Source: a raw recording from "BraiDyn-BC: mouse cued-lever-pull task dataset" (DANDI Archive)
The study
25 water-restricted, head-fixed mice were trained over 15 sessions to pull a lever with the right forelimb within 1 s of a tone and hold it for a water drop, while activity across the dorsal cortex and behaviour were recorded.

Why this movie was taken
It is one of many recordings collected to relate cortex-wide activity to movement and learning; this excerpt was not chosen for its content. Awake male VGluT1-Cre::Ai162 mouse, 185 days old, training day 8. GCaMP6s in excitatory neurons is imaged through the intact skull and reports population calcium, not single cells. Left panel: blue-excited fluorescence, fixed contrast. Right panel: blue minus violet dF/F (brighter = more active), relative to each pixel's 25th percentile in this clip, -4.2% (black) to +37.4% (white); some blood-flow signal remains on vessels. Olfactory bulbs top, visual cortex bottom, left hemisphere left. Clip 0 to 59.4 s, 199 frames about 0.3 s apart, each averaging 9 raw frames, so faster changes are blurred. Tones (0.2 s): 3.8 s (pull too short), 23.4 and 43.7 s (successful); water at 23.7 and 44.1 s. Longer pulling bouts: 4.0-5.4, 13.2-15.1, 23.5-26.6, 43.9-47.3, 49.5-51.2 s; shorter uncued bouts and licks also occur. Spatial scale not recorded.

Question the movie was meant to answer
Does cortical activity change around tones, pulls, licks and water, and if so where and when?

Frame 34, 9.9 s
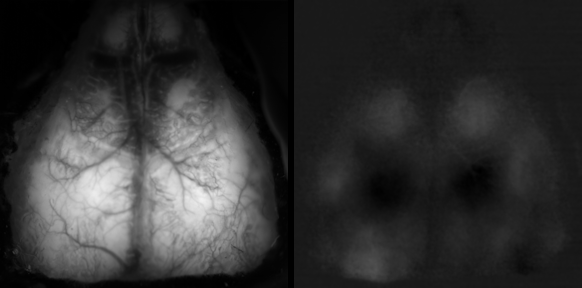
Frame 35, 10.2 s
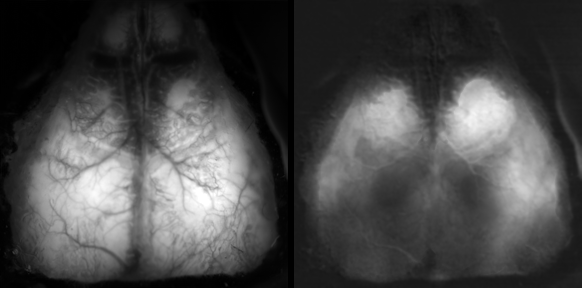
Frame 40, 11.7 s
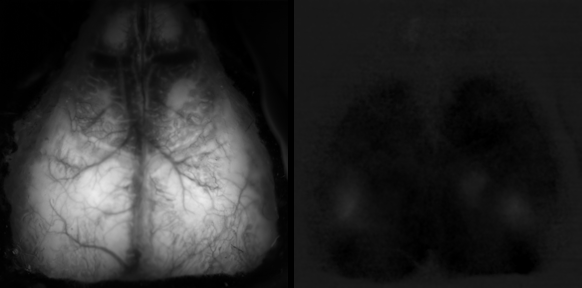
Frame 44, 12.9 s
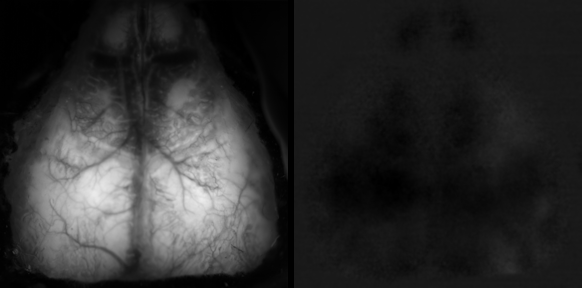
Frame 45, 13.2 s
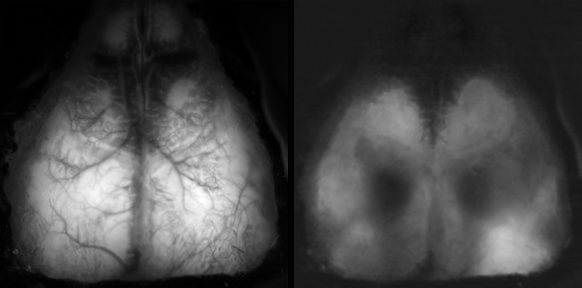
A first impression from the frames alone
A bilateral central dip often comes just before uncued pulls, in the same areas that dominate late in the movement. Seen: compact paired central areas are below baseline or clearly lowest just before several uncued pulls (9.9 s before 10.1; 12.9 s before 13.2; 18.6 s before 18.8; 49.2 s before 49.5; more on the right at 55.5 s before 55.8). They lag as dark islands inside the onset bursts (13.2, 18.9, 31.5 s). What looks like the same territory becomes the brightest cortex later (15.0, 33.9, 50.7 s). The notes discuss single dips and called one instance insufficient; the repetition is stronger. Established: sensory gating around movement is known. Inference: this could be preparatory suppression of limb or trunk cortex, or withdrawal of postural input as the animal becomes still. Exceptions matter: at 37.2 s the right central area is relatively raised before a pull, and 21.9 s shows the pattern with no recorded pull.

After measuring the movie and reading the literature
Central cortex lags at pulls; pre-pull dip unproven
When mice pull a lever, a pair of spots in the middle of the cortex becomes relatively brighter later than its surroundings (40 of 46 pulls in three mice), but the dark look of those spots just before the pull, seen in one mouse, was not clearly darker than in other quiet moments.

First, what failed. A preparatory dip needs the centre to be lower before pulls than at other quiet moments equally long after movement. It is not clearly so. Before 13 uncued pulls the centre averages -0.5% dF/F, against 0.0% in ordinary quiet frames. With strict time matching the centre is below control in 8 of 13 pulls (p=0.22), and centre minus surround in 10 of 13 (p=0.11); in the same mouse on day 1 it is 11 of 13 (p=0.08). Two other mice show no deficit: 3 of 9 and 5 of 10. In uncorrected blue light the central level is below control in only 5 of 12. Pulls at 34.7 and 53.1 s had a raised centre, and a burst at 21.9 s made the same island with no recorded pull. A looser match looked strong (p=0.009) but its controls could fall in central afterglow. With so few pulls, a weak effect in this mouse is not excluded. Paw onset, touch maps and 30 Hz timing could not be tested.

What is seen: frontal, lateral and often visual cortex brighten first, leaving two dark central islands, which later become relatively bright. From the onset frame to about 1.2 s later, centre minus surround rises in 11 of 12 pulls here and 40 of 46 across four movies of three mice. The late excess holds in 42 of 46. The dark island itself holds in mouse #63 (10 of 12, 12 of 13) but not in #130 (4 of 10) or #124 (5 of 11). The lag behind the surround is 0.14 s here (bootstrap 0.09-0.15) and 0.06-0.10 s elsewhere, always below one frame. It survives choosing the region on half the pulls in mouse #63, and is unchanged in blue only.

Could processing make it? The display subtracts a 25th-percentile baseline, which fixes where the resting floor lies and so favours 'at baseline' readings. Averaging nine frames blurs onset: frame 63, cited as pre-pull, includes the 18.8 s pull. Neither explains frames 34 or 165, or the late rise. No drift, repeated frames or substantial clipping was found. The excerpt is one minute of a session, so counts are small.

Untested cause: the central area is probably limb or trunk cortex by position, and feedback from movement would make it late and lasting. Slow decay could contribute. The paper notes paws and nose can move before the lever in its example session.

Nearest opened paper: PMC9671502 reports a negative phase before self-initiated pulls, a leading role of limb cortex, and the confound of recent pulls. What remains new is at most the island shape and its sub-second lag.

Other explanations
1) Preparatory suppression of limb/trunk cortex. Needed tests: pulls against other quiet times at equal time since movement (run: p=0.11 and 0.08 in mouse #63, opposite sign in two other mice); paw-movement onset and touch map (cannot be run). For: 10/13 and 11/13 in #63; looser match p=0.009 and 0.037. Against: absolute centre p=0.22; absent in uncorrected blue centre (5/12 below); the pattern without a pull. About 12%.
2) Withdrawal of postural input as the mouse goes still. Fits decay with time since movement, but predicts low centre in all quiet frames; not separable here from slow GCaMP decay and the percentile baseline. About 35% as a contributor to the resting floor.
3) Blood-flow correction. Cannot make the lag: onset and late counts are unchanged in blue only (10/12, 12/12). It may affect the absolute dip, which is gone in blue (0.22 vs matched 0.07). About 8%.
4) Averaging to 0.3 s. Accounts for frame 63 and limits lag precision; cannot make frames 34, 165 or 186, which end before onset. About 10% as sole cause of the apparent pre-pull timing.

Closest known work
Nearest: PMC9671502 (opened, keyword passages and a long section). Wide-field imaging of self-initiated lever pulls in mice: with a 15 s lockout, a single negative phase starts about 5 s before rewarded pulls; limb somatosensory cortex was generally the most informative area; oscillations before pulls are likely enforced by recent pulls; body movement falls before pulls. Same: low activity before self-initiated pulls, limb cortex, confound of the preceding pull. Differs: seconds-long, rewarded pulls, region averages; no central island relative to its surround in passages read. Left as new: at most the spatial shape (island against ring) and its sub-second lag; no separate suppression is shown.
PMC8285666 (opened, keyword passages): transient suppression of orofacial sensorimotor cortex after a whisker cue, causal in withholding licks; limb/trunk rises in the delay. Differs in area and in being cue-evoked.
PMC12871110 (opened, keyword passages): cortex-behaviour correlation before spontaneous forepaw movement; no central dip in passages read.
PMC12307678 (opened): source.
PMC8786310 (abstract only): human finger planning, widespread deactivation.

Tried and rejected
Circular-shift null for the pre-pull level: centre p<0.01, but equally for frontal/lateral and whole cortex, so it only says pulls follow quiet periods. Loose matching (+/-0.6 s): p=0.009, and <0.001 with controls >0.9 s before a pull; controls could fall earlier, in central afterglow, so replaced by +/-0.21 s. Automatic ROI failed in #124 (edge of search box); replaced by fixed ROIs guided by the lag map. Fixed ROIs in the main movie were first placed on dip frames, so split-half ROI choice was run: it held in #63 (onset 10/12 and 12/13), not in #130 (4/10) or #124 (5/11). Lateness percentile of the ROI (0.97-0.99) is not independent, since the ROI was chosen as late. Anaesthetised stimulus maps were dominated by spontaneous waves. Not run, not possible here: 30 Hz timing, paw-onset alignment, touch map, violet channel alone.

